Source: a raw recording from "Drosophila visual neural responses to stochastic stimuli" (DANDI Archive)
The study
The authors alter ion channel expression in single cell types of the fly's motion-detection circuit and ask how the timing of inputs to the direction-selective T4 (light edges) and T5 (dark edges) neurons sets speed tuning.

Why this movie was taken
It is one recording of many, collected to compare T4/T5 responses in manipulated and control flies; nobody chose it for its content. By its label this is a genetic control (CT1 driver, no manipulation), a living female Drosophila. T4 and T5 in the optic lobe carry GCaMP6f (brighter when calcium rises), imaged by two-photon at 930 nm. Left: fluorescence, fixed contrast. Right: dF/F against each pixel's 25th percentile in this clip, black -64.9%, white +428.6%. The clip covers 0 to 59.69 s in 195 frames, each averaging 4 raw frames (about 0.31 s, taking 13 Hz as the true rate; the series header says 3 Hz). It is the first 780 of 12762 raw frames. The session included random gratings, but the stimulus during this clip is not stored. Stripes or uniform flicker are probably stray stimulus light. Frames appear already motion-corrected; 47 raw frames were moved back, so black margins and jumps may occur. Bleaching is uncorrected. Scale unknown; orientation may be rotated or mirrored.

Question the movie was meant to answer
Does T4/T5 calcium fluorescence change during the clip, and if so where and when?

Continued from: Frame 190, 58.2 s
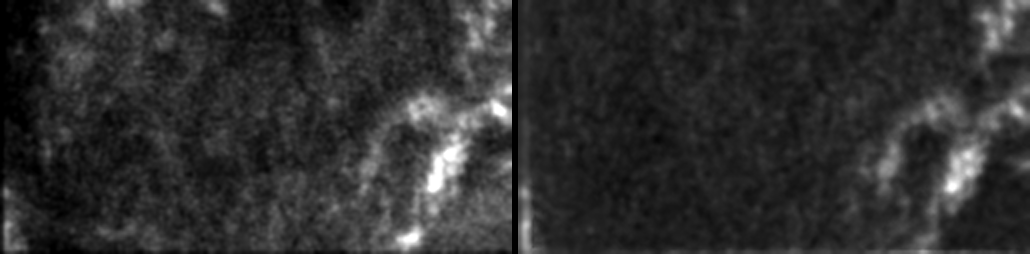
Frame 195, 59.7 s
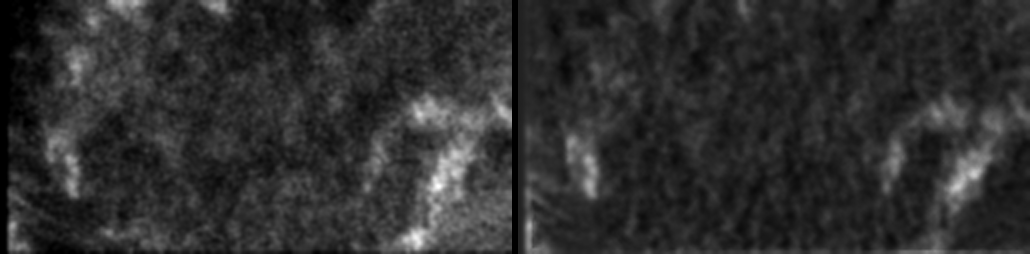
T4/T5 processes beside the border keep raised calcium for at least 1.5 s, probably because input to their receptive fields continues, while other groups switch on and off independently. The arch and the clump inside it keep their places and shape while their signal falls by roughly a quarter to nearly a half from its peak by 59.7 s; the strand to the side edge, strongest at 58.8 s, loses about two thirds. Calcium is therefore declining slowly in place. This differs from the rapid handovers after 32.6 and 45.2 s and makes brief movement a weaker explanation for the 58.2 s response. The corner group above fades by 59.1 s, and a small upper patch brightens at 58.8 to 59.1 s, then sinks.

On the side far from the border, a thin process brightens at 59.4 s and becomes a pair of elongated clumps by 59.7 s. That tissue was already in view and dim, so calcium entry is likely, and in one other control fly the far side of the field also begins to rise at 59.4 s. The upper-edge spots also sharpen slightly, so refocusing could contribute. The clip ends before its decay can be judged.

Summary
T4 and T5 neurons compare inputs that arrive with different delays from neighbouring points in visual space, so preferred motion depolarises them and lets calcium in. In this control fly, labelled processes, probably terminals in the lobula plate, stayed near rest until about 8.6 s, apart from a weak border brightening in the first second or so. Activity then appeared along the border of the brighter tissue and crossed neighbouring groups toward the border corner from 11.1 to 12.6 s. After scattered signals, a chain near the border was active from about 21.5 s, and a second wave ran the same way from 23.1 to 24.6 s. Two further crossings, from 32.6 to 35.1 s and from 45.2 to 47.7 s, ran the opposite way, each passing from group to group across the field in about 2.5 s. A last response began at 57.2 s and held its place to the end of the clip. Moving stimuli crossing adjacent receptive fields explain the waves well: other control flies show them at nearly the same times and in the same directions. The stimulus itself is unknown.

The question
Yes: T4/T5 calcium fluorescence very probably changes, in local groups rather than across the whole neuropil, in bouts that begin near 9, 21, 33, 45 and 57 s, with near-rest periods around 30 to 32 and 53 to 57 s. The best evidence is in steady tissue: the chain and wave from 21.5 to 24.6 s, the start of the crossing from 32.6 to 33.5 s, the handover from 46.5 to 47.7 s, and the arch and clump from 57.5 to 59.7 s. From 10.2 to 12.3 s the tissue sits 3 to 4% of the field width out of place, so dF/F then is mottled, but the wave survives realignment. Around 33.8 and 45.5 to 45.8 s movement, including possible depth shifts, makes shapes less certain. The bright strip at the side edge is artefact in dF/F, because part of its baseline was blank. Resting fluorescence falls by nearly a fifth over the clip, as bleaching would cause; this cannot produce the rises. Visual tuning cannot be judged.

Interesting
First, responses recur about every 12 s, and two other control flies follow much the same schedule, with agreement unlikely by chance (p about 0.007 against shifted records). Those flies' brains hardly moved, so I am fairly sure stimulus epochs, not behaviour, set the rhythm. Aligning the full recording with the stimulus log would confirm it.

Second, the waves run toward the border corner at 11 to 13 and 23 to 25 s but the other way at 33 to 35 and 45 to 48 s, in all three control flies. Active areas overlap more between waves in the same direction than between opposite ones in this fly, which fits differently tuned subtypes across a retinotopic map but could also reflect different stimulus paths. I am confident of the reversal, unsure of tuning. Receptive-field mapping with subtype-specific drivers would test this.

Third, large brain displacements in this fly fall near several strong responses (9.8, 33.8 and 45.5 s), yet controls without them respond too, so displacement is not needed for the signal. Visual motion might evoke movement here. Volumetric imaging with a calcium-insensitive red marker and leg tracking, with and without stimuli, would show how much focus still alters the shapes.

